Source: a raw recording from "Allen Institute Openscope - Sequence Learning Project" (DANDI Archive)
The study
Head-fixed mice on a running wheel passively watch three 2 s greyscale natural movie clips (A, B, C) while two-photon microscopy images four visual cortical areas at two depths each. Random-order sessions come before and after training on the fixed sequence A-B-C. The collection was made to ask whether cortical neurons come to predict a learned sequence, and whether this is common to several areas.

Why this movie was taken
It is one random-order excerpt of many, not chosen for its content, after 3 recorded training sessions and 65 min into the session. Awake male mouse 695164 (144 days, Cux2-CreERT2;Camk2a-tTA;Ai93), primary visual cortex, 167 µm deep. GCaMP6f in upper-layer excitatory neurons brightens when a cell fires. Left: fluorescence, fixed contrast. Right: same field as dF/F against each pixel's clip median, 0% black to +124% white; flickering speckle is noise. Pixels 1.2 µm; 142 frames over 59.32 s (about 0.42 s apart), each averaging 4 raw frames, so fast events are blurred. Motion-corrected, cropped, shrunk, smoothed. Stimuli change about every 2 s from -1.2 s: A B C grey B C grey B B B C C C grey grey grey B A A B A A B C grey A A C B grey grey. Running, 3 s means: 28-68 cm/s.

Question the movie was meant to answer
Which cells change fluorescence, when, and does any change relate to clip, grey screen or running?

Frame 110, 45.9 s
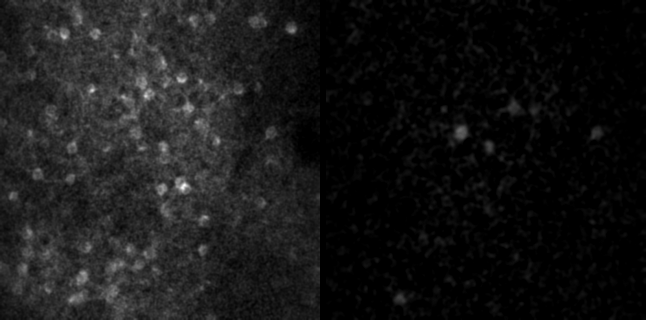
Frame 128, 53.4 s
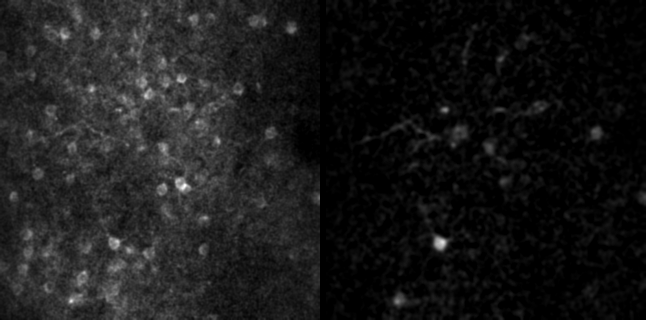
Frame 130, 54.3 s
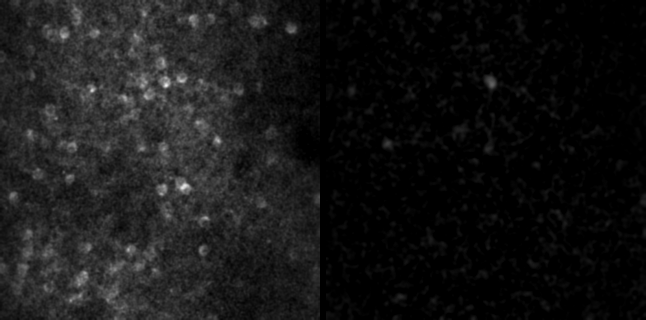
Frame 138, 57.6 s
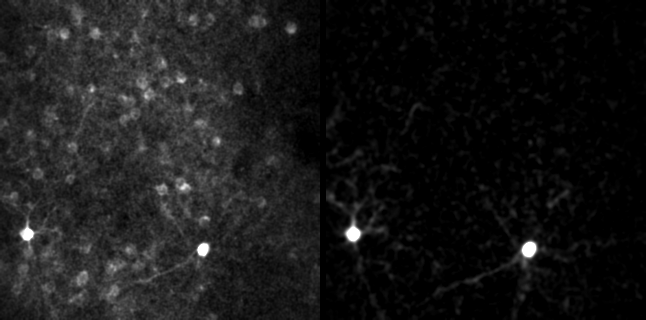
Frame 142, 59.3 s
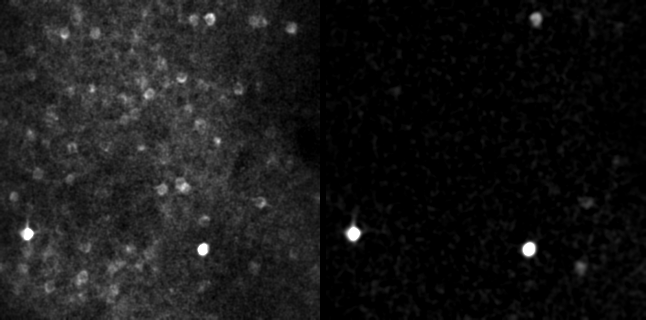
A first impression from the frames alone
Strongest sustained burst follows the only B-to-grey transition, where the trained order would have given C. Frames: within about 0.4 s of grey onset (57.2 s) two widely separated neurons rise together. By 57.6 s both exceed the display limit with long dendrites, and they stay there to 59.3 s. By the stimulus list, the other four grey periods follow C and only this one follows B. The lower-right cell also fired in a grey after C (12.2-13.0 s), but the lower-left cell shows no comparable burst elsewhere in the excerpt. Inference: the lower-left cell may respond to the omission of C after B. Clip-B offset, ordinary grey preference, spontaneous firing or running could look the same. This is a single event and the movie stops before it ends.

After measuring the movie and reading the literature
Two mouse visual neurons fire on blank screens
Two nerve cells in a mouse's visual cortex fired hard and long when a blank screen followed clip B, but in this one minute each of their eight bursts began on a blank screen, some of them after clip C, so a taste for blank screens explains it better than surprise at a missing clip.

The test that would decide this, repeated B-to-grey, C-to-grey and A-to-grey transitions in the same cells before and after training, cannot be run on the movies available. What follows rests on one minute, two cells and one B-to-grey transition.

The event is real. Two upper-layer V1 neurons about 176 pixels apart rise in one frame, 0.32 s after the screen turned grey at 56.9 s, and are still at display saturation when the movie stops. The field does not move, surrounding neuropil barely changes, and dendrites light up.

The reading as a response to a missing C is not supported. All eight onsets of the two cells fall in grey, which fills a quarter of the frames: three of three for the lower-left cell and five of five for the lower-right. Sixteen detection settings per cell gave no onset outside grey (p 0.007-0.028). The lower-right cell responded at three of four C-to-grey transitions. The other eight B presentations started nothing.

The lower-left cell is less certain. It answered one of four C-to-grey transitions, weakly (0.33), plus a marginal event in grey after grey (0.15). Its last event is at least four times larger. An omission effect on its gain therefore remains possible.

'Strongest sustained burst' does not hold either. Peaks are clipped. The lower-right cell's unclipped halo is similar after C and after B (0.44 and 0.56), and a third cell stayed bright for twelve frames, mostly in the grey run after C.

In a training movie of the same field two days earlier, without grey, both cells are almost silent through 31 clips. That fits grey preference, but the mouse was also motionless. In three other random-order movies B-to-grey recruits no more cells than other grey onsets, although in this movie it recruits five against one to three.

The mouse was slowing at the end, and the lower-right cell's two largest bursts fall in the two slowest three-second bins. Behaviour may set response size; pupil and fine running were not available. The field's excess of grey-preferring cells is not significant (10 of 81, p 0.07).

Grey-responsive layer 2/3 cells, some active about 300 ms after grey onset, are reported after sequence training in PMC10849505. STIM-OFF neurons, suppressed by images and modulated by running and pupil, are in PMC12094227. No paper from this dandiset was found.

Conclusion: seen, two cells whose onsets were confined to grey in this minute; inferred, grey preference with variable gain (about 65%). An omission signal is about 6% likely. The cause is untested.

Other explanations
1. Slowing or another state change, alone or boosting grey responses (about 18% as main cause). For: LR's two largest bursts fall in the two slowest 3 s bins (28 and 29 of 28-68 cm/s); rho with speed LR -0.48, p 0.03, LL -0.30, p 0.20. Against: LR and LL also have smaller grey events at about 49-64 cm/s, and are flat in the 41-44 cm/s bins; those bins hold clips, so an interaction of slowing with grey is not excluded.
2. Omission of C after B (about 6%, only LL is a serious candidate). For: 1 of 1 B-to-grey, LL's largest event; 5 cells recruited against 1-3 after C in this movie. Against: events after C, where C had just been shown (LR 3 of 4, LL 1 of 4); LR's C-to-grey peak is similar; 0 of 3 other random-order movies show it.
3. Clip B or its offset (about 2%). For: B precedes the burst. Against: the other 8 of 9 B presentations start no event in either cell; the only raised value, LR 0.17 in B at 12.8 s, is decay.
4. Spontaneous bursting by chance in grey (about 8%). For: few events. Against: circular-shift p 0.007-0.028 per cell.
5. Artefact (about 1%). Against: constant registration, flat neuropil, dendrites, soma-shaped events.

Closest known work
Nearest, PMC10849505 (opened, passages): layer 2/3 two-photon imaging in mouse V1 with multi-day ABCD training. Same: cells classed as grey responsive, and a subpopulation active about 300 ms after grey onset (here the first raised frame is at 0.32 s, resolution 0.42 s). Its omission effect is in B-responsive cells with B held on screen; only 1 of 107 fired exclusively at omission. Differs: 250 ms gratings, fixed order. What is left as new: nothing beyond two further examples, with natural movies.
PMC12094227 (opened, passages): Neuropixels omission study. Same: STIM-OFF cells suppressed by images, active in grey intervals and omissions, not image-specific, strongly modulated by running and pupil; no time-locked omission response in visual cortex. Differs: spikes, task mice, 250 ms images.
PMC11787536 (opened, passages): unexpected grey omissions trigger task-independent signals in VIP and excitatory cells. Differs: task, flashed images, population decoding.
PMC7043888 (not opened, abstract only): VIP and excitatory dynamics with familiar or novel images.

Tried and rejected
Motion or splice artefact. Neuropil spread (subtraction leaves the onset counts unchanged or one higher). Processing: each frame averages 4 raw frames, so latency is known only to 0.42 s and simultaneity of the two cells cannot be finer; smoothing could not make soma-shaped events with dendrites at two sites about 176 px apart; fixed contrast clips peaks, so amplitudes are lower bounds; dF/F against the clip median cannot create grey timing; the excerpt cuts the last event, so its length is a lower bound, and it holds only one B-to-grey. Ranking by peak (clipped; halo used). B-to-grey population effect in other movies (none). Running as sole cause (confounded). Grey-preferring cells per movie against chance: main 10 vs 3.3, p 0.07; rec_16015426 7 vs 4.1; rec_16015596 4 vs 2.3; rec_16014675 0 vs 1.2; none significant. Corrected from my first draft: B presentations without an event are 8, not about ten. Two searches for grey-preferring or suppressed-by-contrast cells gave no closer title.

